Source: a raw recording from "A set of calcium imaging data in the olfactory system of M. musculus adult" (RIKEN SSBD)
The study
Two-photon GCaMP imaging in living adult mice of olfactory sensory neurons and of mitral/tufted cell dendrites in olfactory bulb glomeruli, under controlled nasal airflow and odor presentation. Series vary airflow rate, odor, dilution, and periodic versus continuous airflow.

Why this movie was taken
It is one trial (field anterior3, trial 3) of an airflow-rate series, with airflow at rate 100 (probably mL/min); another trial of this field used rate 300. It shows mitral/tufted dendrites in glomeruli; the GCaMP variant is not recorded. Both panels show the same 509 x 509 µm field, 1.99 µm per pixel. Left: fluorescence (gray, fixed contrast, lightly smoothed). Right: dF/F against the 0-9 s mean, blurred by 4 µm, offset not subtracted; black no change, red +30%, yellow +80%, white +150% or more, blue -25%, cyan -50%. 104 frames, 0.429 s apart (3-frame running mean), cover 0.0-44.2 s of 45 s. Stimulus times are not recorded; onset near 13 s is inferred from sampled trials of the series, and the end is unknown. Motion and bleaching are uncorrected. Sniffs are not resolved; fast flicker or banding may be aliasing.

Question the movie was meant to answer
Does fluorescence in this field change during nasal airflow at this rate, and if so where, when and in which direction?

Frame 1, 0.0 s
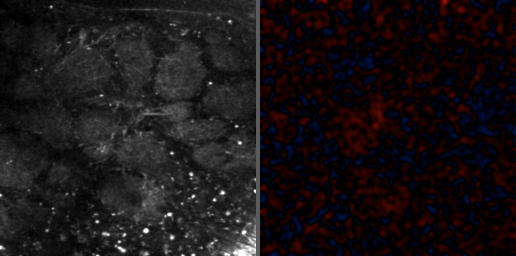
The mitral and tufted cells of the olfactory bulb are at rest here, before the inferred start of airflow. Each rounded patch of faintly glowing neuropil is a glomerulus, where their branched apical dendrites meet sensory axons, and the brighter strands threading between patches are probably dendrite shafts. The darker gaps probably hold juxtaglomerular cell bodies and vessels that lack the sensor. The scattered bright dots may be autofluorescent or sensor-filled debris, so I would not read them as activity.

In mice generally, sensory neurons sharing one odorant receptor converge on a given glomerulus and release glutamate onto these dendrites; spikes and synaptic input raise calcium, which GCaMP reports. Local interneurons can also suppress them. Many sensory neurons respond to mechanical force as well as odor, so airflow alone could excite some glomeruli and, through inhibition, quiet others. This trial tests that at the rate-100 setting.

For now the change map is mostly fine-grained noise, with no glomerulus strongly active. A central glomerulus and its neighbouring strands sit weakly above their own baseline mean, as does, more faintly, a deeper-lying or neighbouring patch. That could be spontaneous or breathing-linked activity, but slight motion or early bleaching could produce it too.

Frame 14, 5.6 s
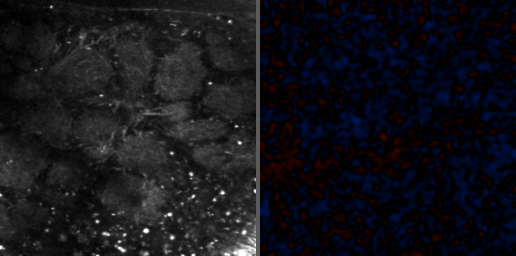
The mitral and tufted dendrites stay at rest through this pre-airflow stretch, and no glomerulus develops a sustained calcium rise. The central glomerulus and its strands, weakly raised at first, lose that excess by about 1.7 s and lie at or slightly below their mean by 4.7-5.6 s. A fall within one to two seconds, largely confined to one glomerulus, fits GCaMP decaying after a brief spontaneous or breath-driven input better than it fits bleaching, which should dim the whole field gradually. A small focus shift remains possible.

Glomeruli at one edge also rise faintly near 1.7 s and then return. By 5.6 s much of the field sits slightly below its mean, except for a weakly raised patch among the glomeruli on the opposite side. Because the dip is so shallow and widespread, and crosses glomerular borders, tissue motion or a shared slow fluctuation is likelier than targeted inhibition. These fluctuations set the background that any airflow response must exceed.

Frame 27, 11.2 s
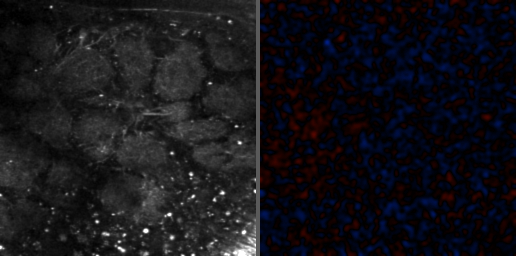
The mitral and tufted dendrites still show no sustained response, as expected if the airflow has not yet begun. Their calcium signal wanders weakly: glomeruli in one half of the field rise slightly at 8.2-8.6 s and return by 9.4 s. One glomerulus at the field's far edge, beside the bright debris, dips by about 5% at 9.0-10.3 s and is largely back by 11.2 s. The upper limit of that dip runs straight along the scan, so a brief disturbance shared across the field probably adds to any real drop in input. These excursions are shallow and brief, unlike targeted excitation or inhibition.

At 9.0-9.9 s a short, elongated process over one large glomerulus brightens by roughly 20% and is dim again by 11.2 s. The surrounding tissue shifts by only about a tenth of a micrometre, and the process gains signal along its length without a matching loss beside it, so a calcium transient in a single dendrite is likelier than movement. Small paired changes in a neighbouring strand could still be motion.

By 11.2 s a cluster of glomeruli on the side weakly raised at 5.6 s is faintly up again, less tied to one edge glomerulus. Whether this fades or grows should show if it is baseline fluctuation.

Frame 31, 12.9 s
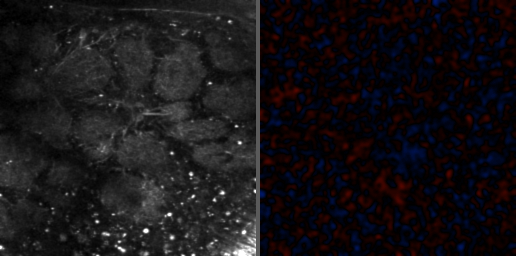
The mitral and tufted dendrites still fluctuate around rest, but the pattern now follows individual glomeruli more closely. From 11.6 s one glomerulus just below the central strands dips by about 3%. By 12.0 s its neighbour in the debris-rich zone rises by a similar amount, as does neuropil around a tuft of bright strands on the other flank. All three persist to 12.9 s, although the dip shrinks toward one side of its glomerulus.

Because each glomerulus receives its own receptor-defined input, neighbours can drift in opposite directions. Lateral inhibition could link this rise and dip, but the dip comes first, so separate spontaneous or breath-linked fluctuations, or slight focus shifts, are likelier. Both changes begin before the inferred airflow onset, so I would not call them responses yet.

The cluster raised at 11.2 s has mostly faded, supporting baseline fluctuation there.

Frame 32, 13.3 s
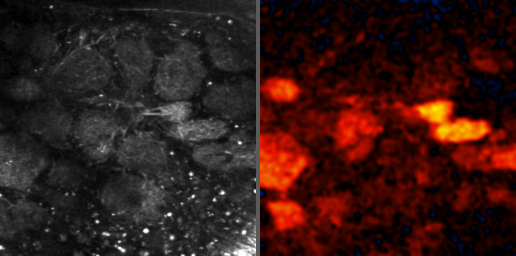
The mitral and tufted dendrites now respond in selected glomeruli, at the inferred airflow onset. Within one 0.43 s step, two adjoining glomeruli beside the central strands jump to about +55% on average, with cores near +70%. A large edge glomerulus on the opposite flank, two smaller ones near it and part of another at the far edge rise less, by about +20 to +35%, and the glomerulus bearing the bright tuft rises by about +25%.

Neuropil fills in up to sharp glomerular borders while structures stay in place, which argues for calcium entry rather than motion. Strands entering one of the strongest glomeruli brighten too, consistent with its dendrite shafts sharing the signal. Probably airflow is driving a subset of receptor-defined sensory inputs, by mechanical force or trace odor, and glutamate depolarizes these dendrites. Several large glomeruli rise by less than +10%, so the drive is selective or their response is later. The faint rise elsewhere may be weak input or out-of-focus light.

No clear suppression appears: the earlier dip below the strands has gone, replaced by a weak rise. The glomerulus in the debris zone also steps up slightly, by no more than the faint rise around it. Frame averaging probably blunts this onset.

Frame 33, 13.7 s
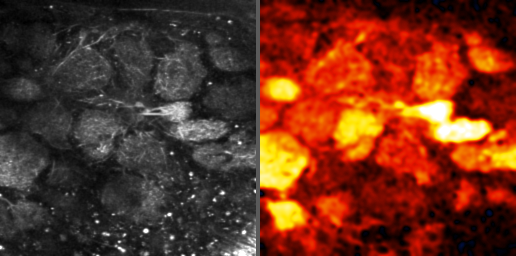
The mitral and tufted dendrites take in more calcium, and the response spreads from a few glomeruli to most of the field. The two strongest beside the central strands now average about +130%, with cores at or above the map's +150% ceiling, while the large edge glomerulus, its smaller neighbours and the tuft-bearing one reach about +80%. The strands running from the strongest pair brighten along their length, as does a small rounded body on them, perhaps a cell soma, so the signal probably extends beyond the synaptic tufts.

Several large glomeruli that had barely changed now rise by roughly +25 to +40%, so selectivity is better read as graded drive than as all-or-none. Their borders are visible, suggesting true weak input, although out-of-focus light probably adds to the diffuse rise. They may lag, or simply have been hidden in noise; frame averaging also stretches the climb.

One glomerulus on the strong pair's flank and much of the debris-rich zone rise only about +10 to +15%. Such unequal changes argue against a field-wide artifact. No suppression is evident.

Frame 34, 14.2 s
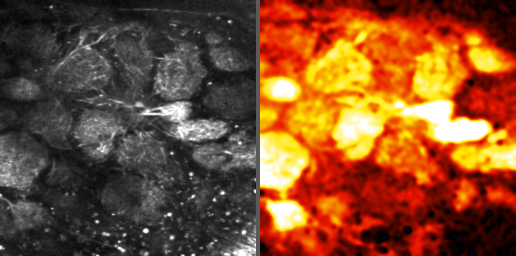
The mitral and tufted dendrites are still gaining calcium, and the weaker glomeruli are catching up. The large glomeruli that stood near +30% now reach roughly +60 to +90%, about double in one step, whereas the large edge glomerulus, already near +80%, grows proportionally less. The late group therefore probably rises with a lag, as expected if weaker or slower sensory input needs longer to recruit these dendrites, although frame averaging blurs the timing.

The early order largely holds: the strongest pair exceeds the map's ceiling, so its further rise cannot be judged, and the tuft-bearing and small edge glomeruli approach or pass +150%. The rounded body on the strands also reaches about that level, consistent with calcium entry beyond the tufts.

The flank glomerulus directly beside the strongest pair rises only faintly. Scattered light therefore cannot explain much of its neighbours' rise, and it probably receives little drive or is held down by local inhibition. Nothing falls clearly below baseline.

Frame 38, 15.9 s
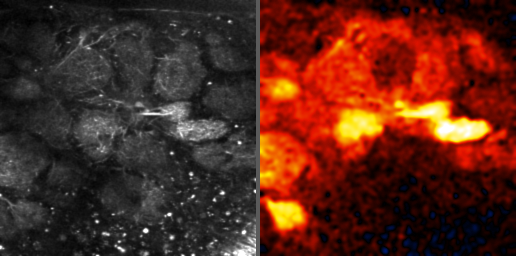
The mitral and tufted dendrites reach their calcium peak near 14.6 s and then recover, quickly but unevenly. The large glomeruli beneath the long strand bundle climb to around +100% or more, then fall to about +30% by 15.9 s. The glomerulus between the tuft-bearing one and the strong pair has already stopped rising by 14.6 s and is almost back to baseline by 15.9 s. Weak drive therefore does not always mean a late response.

The strong pair, the tuft-bearing glomerulus and a small edge glomerulus stay elevated, from about +80% to above +100%. Larger calcium loads take longer to clear, but continuing input probably contributes too. Within the tuft-bearing glomerulus, the end holding the bright tuft decays faster, perhaps because its dendrites receive different input or a second glomerulus adjoins there.

Receptor adaptation, feedback inhibition or the end of the airflow could each drive this decline; without stimulus times they cannot be separated. Structures stay in place, and the scattered sub-baseline specks look like noise rather than suppression.

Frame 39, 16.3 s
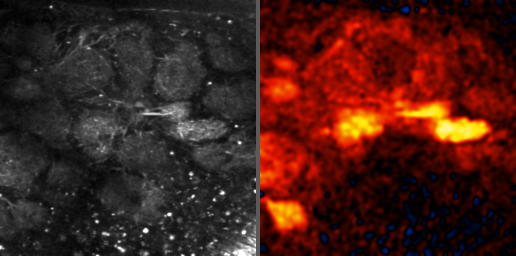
The mitral and tufted dendrites keep clearing calcium, and the whole response shrinks together while its ranking holds. In one 0.43 s step the elongated member of the strong pair falls from about +120% to +85% and its partner from about +95% to +60%. The tuft-bearing glomerulus drops to about +65%, and the small edge glomerulus across from it from near +55% to about +35%. The large glomeruli beneath the strand bundle slip to about +20%. A loss of roughly a quarter to a half per step suggests that input has dropped sharply and that calcium clearance plus GCaMP unbinding now set much of the pace. The elongated and tuft-bearing glomeruli lose a smaller fraction, so some residual drive there remains possible.

Part of the strand bundle stays slightly above the neuropil beneath it, and a small spot beside the tuft-bearing glomerulus fades less than its surroundings. These may be a dendrite shaft and a juxtaglomerular cell body clearing calcium more slowly. Sub-baseline specks in the debris zone do not fill any glomerulus, so suppression is still not evident.

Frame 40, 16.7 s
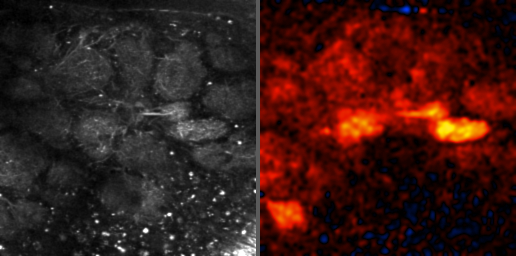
The mitral and tufted dendrites go on clearing calcium where the response was strong, but the strong pair now separates. The elongated member still averages about +60%, while its partner, which carries the bright strands, slips to roughly +40%, as do those strands. Such different levels in adjoining glomeruli favor separate receptor-defined inputs, with the elongated one probably still driven or clearing a larger load.

The tuft-bearing glomerulus falls from about +65% to +45%. The small edge glomerulus across from it drops to around +20%, and the one in the corner beyond the large edge glomerulus dims to just under +40%. The small spot beside the tuft-bearing glomerulus again fades little, supporting a distinct, slower-clearing compartment.

By contrast, the large glomerulus beneath the strand bundle has almost stopped falling, near +20%, and the flank glomerulus at the opposite edge looks slightly higher. A weak breath-linked input could sustain them, but the difference is within baseline flicker. No glomerulus is clearly suppressed.

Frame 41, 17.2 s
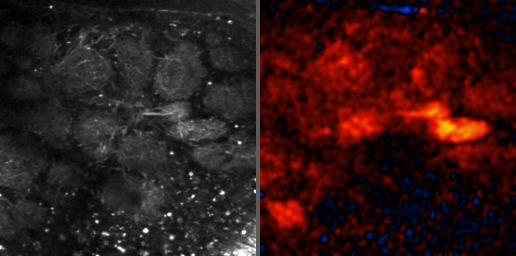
The mitral and tufted dendrites keep clearing calcium, but at different rates in different glomeruli. The tuft-bearing glomerulus falls from about +45% to +25%, and the corner glomerulus from just under +40% to +25%. In the strong pair, the elongated member slips from about +60% to +45%, while its partner falls less, to about +35%. The strands entering that partner lose about a quarter, however, so its dendrite shafts do not share the slower decay. The gap between the pair narrows, which weakens my earlier idea that the elongated one was still more strongly driven. Weak, uneven residual input, perhaps breath-linked, could slow the partner's decay, but one step is little evidence.

A short process in a large glomerulus beneath the strand bundle edges up while several other weak responders fade. It lies where a process brightened at 9.4 s, although the change is still small.

Shallow sub-baseline patches now join up in the debris zone and reach the glomerulus below the central strands. They are patchy and cross borders, so bleaching, slight focus drift or noise is likelier than inhibition, unless they deepen within glomeruli.

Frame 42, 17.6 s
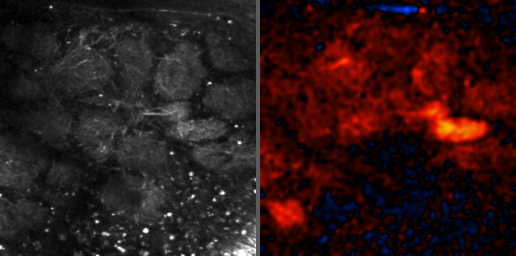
The mitral and tufted dendrites keep clearing calcium, and the glomeruli again lose it at different rates. The tuft-bearing glomerulus drops from about +25% to +17%, the strong pair's partner from +35% to just under +30%, and the strands entering the partner dim sharply to about +20%. The partner's slowdown at 17.2 s was therefore probably flicker, not residual input. Its elongated neighbour falls only slightly, to just over +40%, so the gap widens again and longer-lasting drive or a larger calcium load there remains plausible. The corner glomerulus also hardly falls.

The small spot beside the tuft-bearing glomerulus has faded to about +20%, so its clearance was delayed rather than very slow.

In the large glomerulus beneath the strand bundle, the bright part sharpens into a thin streak while the surrounding neuropil fades. It occupies the place that brightened at 9.4 s, so one dendrite with its own calcium signal is the likeliest source, though a small tissue shift cannot be excluded.

Sub-baseline patches thicken within the glomerulus below the central strands, which also dipped before airflow. Weak inhibition is possible, but similar patches across the debris zone favor drift or bleaching.

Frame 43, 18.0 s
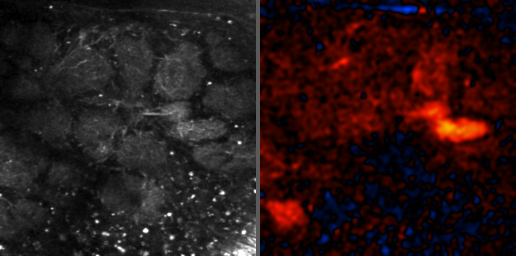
The mitral and tufted dendrites now divide into glomeruli that have nearly recovered and a few that hold their calcium. The large weak responders beneath the strand bundle fade to around +10%, and the tuft-bearing glomerulus slips to just over +10%. The strong pair and the corner glomerulus barely change: the elongated member stays near +40%, its partner just under +30% and the corner one just over +20%, and the strands stop dimming. This plateau after fast early decay fits weak continuing input to the most strongly driven glomeruli better than simple clearance, though slow removal of a large calcium load could look similar.

The thin streak over the large glomerulus dims by about a quarter while the neuropil around it loses more. A dendrite with its own calcium signal remains the likeliest source. A dip persists along a bright fibre at the field's edge, showing a displacement of roughly half a micrometre that could still contribute.

The glomerulus below the central strands now carries a broader, still shallow sub-baseline patch. That modestly strengthens the case for local inhibition, but similar patches beyond it keep drift or bleaching likely.

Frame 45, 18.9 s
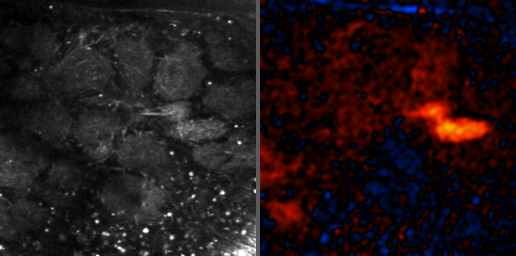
The mitral and tufted dendrites now hold raised calcium mainly in the strong pair, while most other responders keep clearing it. The elongated member stays near +40%, with a core above +50%, and its partner is steady at about +30%, so both have stopped decaying for about a second. Simple clearance should continue downward, so weak sustained or breath-linked input to this pair becomes more likely. The corner glomerulus, which I grouped with this plateau at 18.0 s, instead falls from just over +20% to about +13%, so its pause was probably flicker.

The thin streak over the large glomerulus fades by 18.5 s and is nearly gone by 18.9 s, while the small displacement behind the edge-fibre dip persists. Displacement alone therefore does not explain the streak, and a brief calcium signal in one dendrite is the better reading.

The sub-baseline patch in the glomerulus below the central strands becomes more continuous, as local inhibition could produce, but it remains only a few percent deep and spills toward the debris zone, so drift or bleaching is still possible.

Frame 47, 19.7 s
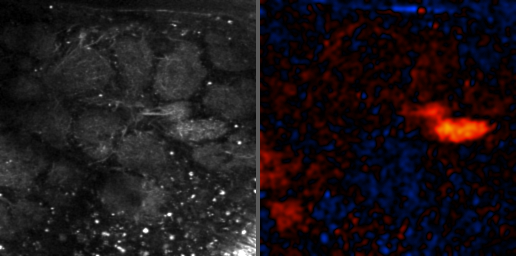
The mitral and tufted dendrites are nearly back to rest in the weak responders, and the strong pair splits again. The elongated member stays near +40%, while its partner and the strands entering it hold through 19.3 s and then dim to about +15 to +20%. The partner's plateau that I read as sustained input was therefore brief. Continuing drive, or slow clearance of a larger load, is now best supported only in the elongated glomerulus.

The large glomeruli beneath the strand bundle, and the one above the pair, fade toward baseline. The large edge glomerulus and the corner one barely change, near +7% and +12%, so a small residual signal remains in those inputs too.

The sub-baseline patch below the central strands spreads across its glomerulus and past its borders, and faint dips appear at the far upper edge of the field. Such widening favors bleaching, drift or a shared baseline decline over targeted inhibition, though local inhibition could still contribute.

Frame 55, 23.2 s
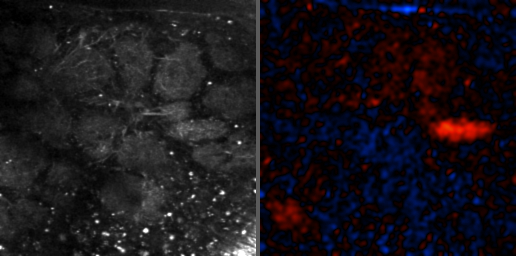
The mitral and tufted dendrites of the elongated glomerulus finally lose their plateau. They average about +35 to +40% until 22.3 s, then fall to just over +20% by 23.2 s. Slow clearance of a large calcium load should not hold level and then speed up, so continuing input probably sustained this glomerulus and is now weakening, through adaptation, inhibition or reduced airflow. Its partner and the entering strands fade earlier, apart from a small bump at 21.5 s, and are nearly at rest by 22.7 s.

The round glomerulus above the pair and the large ones beneath the strand bundle rise weakly, to about +5 to +8%, at 21.0-21.9 s, then subside. The round one fills to its border, so breath-linked or spontaneous input is plausible, but the corner glomerulus dims meanwhile and then recovers, so slight tissue tilt is possible too.

The large edge glomerulus returns to baseline. The shallow sub-baseline patch shrinks during the weak rise, then widens into the tuft-bearing glomerulus, which had responded strongly. Both are only about 3% low, so a shared shift and local inhibition cannot yet be told apart.

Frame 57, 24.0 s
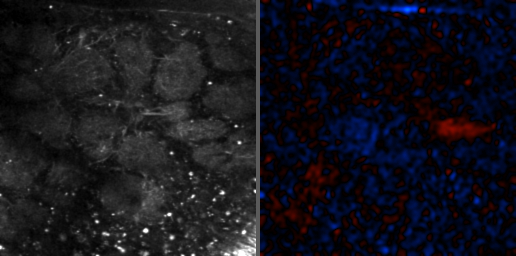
The mitral and tufted dendrites of the elongated glomerulus keep losing calcium, falling from just over +20% to under +10% in two steps. A loss of more than half in under a second resembles the early recovery after the peak, so the input that sustained its plateau has probably largely stopped and clearance now sets the pace. Stimulus times are unknown, so adaptation and the end of airflow both remain possible.

The round glomerulus and those beneath the strand bundle return to baseline, and the corner one fades too, so their weak late rise was transient. A small glomerulus beside the large edge one rises faintly, by about 4%, at 24.0 s.

The clearest sub-baseline patch is now in the tuft-bearing glomerulus, one of the strong responders. It is about 5% low, roughly 3 to 4% below the neuropil just around it, and largely follows its border. Bleaching or a shared shift should not pick out one glomerulus, so an undershoot after strong excitation, through reduced tonic sensory input or local inhibition, is plausible. A dip along bordering strands and a slightly low field mean that drift may add to it.

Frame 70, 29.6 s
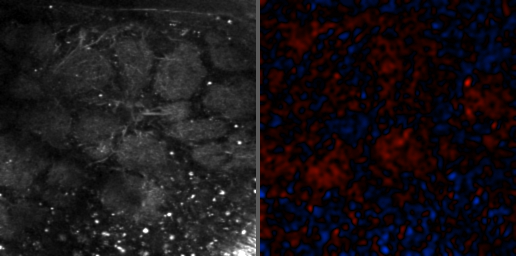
The mitral and tufted dendrites finish clearing the airflow-onset response, then show weak, unsynchronized changes. The elongated glomerulus drops from about +9% to baseline by 24.5 s and stays there, so the drive behind its plateau has ended.

Other glomeruli then rise in turn, by roughly +4 to +10%. The small one beside the large edge glomerulus strengthens from 24.9 s, reaches nearly +10% at 26.2 s and stays raised. The one between the strand bundle and the round glomerulus follows at 25.7-27.9 s, then one at the opposite edge brightens briefly at 27.9 s. Spontaneous or breath-linked input could stagger them, but in the rate-300 trial of this field the small glomerulus also rises after the main response, so a delayed rebound or disinhibition is plausible there.

The glomerulus below the central strands climbs above baseline from 27.9 s, so its earlier dip was reversible, not bleaching. The edge fibre loses its dip gradually over 25-29 s, so a small tissue or focus shift may contribute. The tuft-bearing glomerulus stays about 4% below the neuropil around it, even as neighbours rise. It undershoots in the rate-300 trial too, which favors a local effect over drift.

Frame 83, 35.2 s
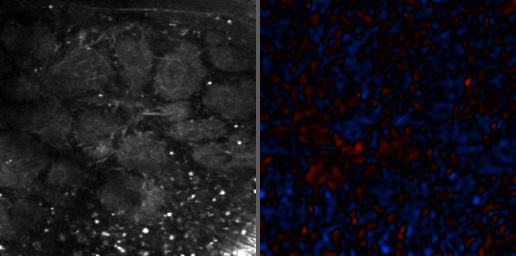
The mitral and tufted dendrites remain near rest, with weak calcium rises that come and go in individual glomeruli and nothing approaching the airflow-onset response. The glomerulus below the central strands fills out to about +6% at 30.5 s, loses its excess by 32.6 s, then rises more weakly at 34.3 s and partly fades again. Brief breath-linked or spontaneous input could produce this repetition. The small glomerulus beside the large edge one stays raised more steadily, weakening around 33.5 s, while the one at the opposite edge is back to baseline by 31.3 s.

From 32.6 s much of the field sits about 1% low, across glomerular borders, a shared baseline shift rather than inhibition. The tuft-bearing glomerulus is the exception: most of it stays 3 to 4% below the neuropil around it, so its local undershoot persists. The bright debris keeps nearly constant paired rises and dips, showing a lasting small displacement. Since that offset barely changes while these glomeruli do, sideways motion alone is a poor explanation, though focus drift remains possible. The bright tuft rises faintly at 35.2 s, too briefly to interpret.

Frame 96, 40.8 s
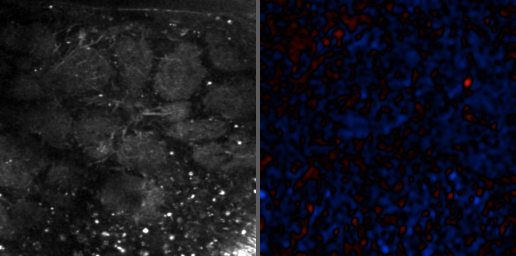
The mitral and tufted dendrites settle closer to rest, with only brief, weak calcium rises that move between glomeruli. The rise in the bright tuft and the one below the central strands both largely vanish by 36.0 s. The small glomerulus beside the large edge one lingers, fades by 37.8 s and partly returns at 39.1 s, so its elevation is less steady than I described. Faint rises elsewhere also fail to last, and dim neuropil beyond the strand bundle is slightly up at 40.8 s. Spontaneous or breath-linked input could produce this, but most of it is close to flicker.

Most of the tuft-bearing glomerulus stays about 4 to 5% below baseline through the interval, while the neuropil just around it is only about 1 to 2% low. Its contrast with those surroundings makes lower resting input or lingering local inhibition after the response likelier than bleaching alone; focus drift could still contribute. The bright debris keeps its paired offsets, showing that the small displacement persists. No second airflow-like response appears.

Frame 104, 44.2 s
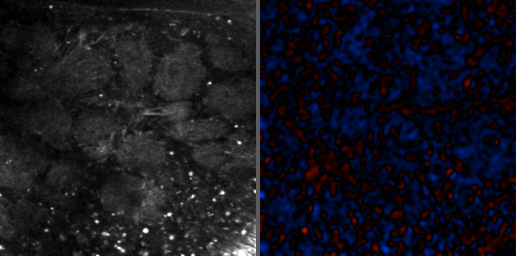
The mitral and tufted dendrites end the trial near rest, with no second response. The weak rise in dim neuropil beyond the strand bundle fades by 42.1 s. The glomerulus in the debris zone is faintly up in places at 42.5-42.9 s, and the small glomerulus beside the large edge one is up by about 3% at 44.2 s. The latter has risen repeatedly since 24 s, so weak input there is plausible, though these last rises are close to flicker. A faint band at 44.2 s crosses several glomeruli, so scan aliasing or slight motion explains it better than synaptic input. The tuft-bearing glomerulus is now only about 2% lower than the neuropil around it, so its undershoot has lasted some 20 s but is mostly fading.

Calcium thus rose in graded fashion across many glomeruli at the inferred airflow onset, peaked near 14.6 s and recovered by about 25 s. In the rate-300 trial of this field most glomeruli stayed raised to at least 22 s. If timing was shared, the early decay here happened during airflow, favoring adaptation, inhibition or weaker drive over its end.

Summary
Each glomerulus pools input from sensory neurons that, in mice generally, share one odorant receptor. Their glutamate depolarizes mitral and tufted dendrites, and GCaMP reports the resulting calcium rise. Until 12.9 s these dendrites showed only weak, shifting fluctuations. At 13.3 s calcium jumped in selected glomeruli, and by 13.7-14.2 s most of the field had joined in graded fashion. The cores of the strongest adjoining pair exceeded +150%, the strands entering one of them brightened too, and one neighbour on the pair's flank reached only about +35%. The response peaked near 14.6 s. Most glomeruli then lost calcium within about three seconds, while the pair and a corner glomerulus decayed more slowly. The elongated member of the pair held near +35 to +45% until 22.3 s, then fell to baseline by 24.5 s. Afterwards the tuft-bearing glomerulus, a strong responder, sat about 4 to 5% below baseline for much of the trial, and a small glomerulus near it rose by up to 10%. Adaptation, feedback inhibition, falling input and calcium clearance could all have shaped this recovery.

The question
Yes: fluorescence rises, and the movie answers where, when and in which direction clearly, but links the change to airflow only partly. The rise starts at 13.3 s, involves most glomeruli by 13.7 s and peaks near 14.6 s. It is strongest in the central pair, the edge and corner glomeruli and the tuft-bearing one. The 17.2 s and 23.2 s frames show uneven recovery, and 44.2 s shows near return to rest. Sharp glomerular borders and drift under a micrometre argue against motion. No glomerulus is clearly suppressed at onset; the one decrease that follows a glomerulus is the late, shallow undershoot in the tuft-bearing one. The rate-300 trial of this field starts at the same time in the same glomeruli and reaches similar peaks, but stays raised far longer, to at least 22 s, so rate may set duration more than peak. With one trial per rate compared, no recorded stimulus times and no no-airflow control, airflow remains the probable cause. Airflow alone is known to drive sensory axons in about half of glomeruli, to varying degrees [PMC13116878].

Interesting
1. The elongated glomerulus held a plateau for seconds after its partner declined, then fell quickly from about 22.5 s. Slowly adapting sensory input that ended with the airflow, or prolonged local excitation, could explain it. I am fairly confident of the plateau, less of its cause. Vary airflow duration with recorded on and off times, and image sensory terminals and dendrites together.

2. After the response the tuft-bearing glomerulus undershot and the small one near it rose, and both changes recurred in the rate-300 trial, with a deeper undershoot of 8 to 9%. Reduced tonic input or local inhibition could cause the first, and rebound or disinhibition the second. With odors, suppressed mitral and tufted calcium nearly always accompanies reduced glutamate [PMC8059884], so reduced input deserves testing first. Image glutamate there, then block GABA receptors locally.

3. Glomeruli differed in timing: the large ones beneath the strand bundle had reached under a tenth of their peak when the pair had reached nearly a third, and this order repeated at rate 300. The flank glomerulus was late and weak in both trials. Input strength and local circuitry may set latency and duration separately. The order is fairly secure, its cause a guess. Test with faster imaging, recorded respiration, and filtered versus odorized air at several rates.

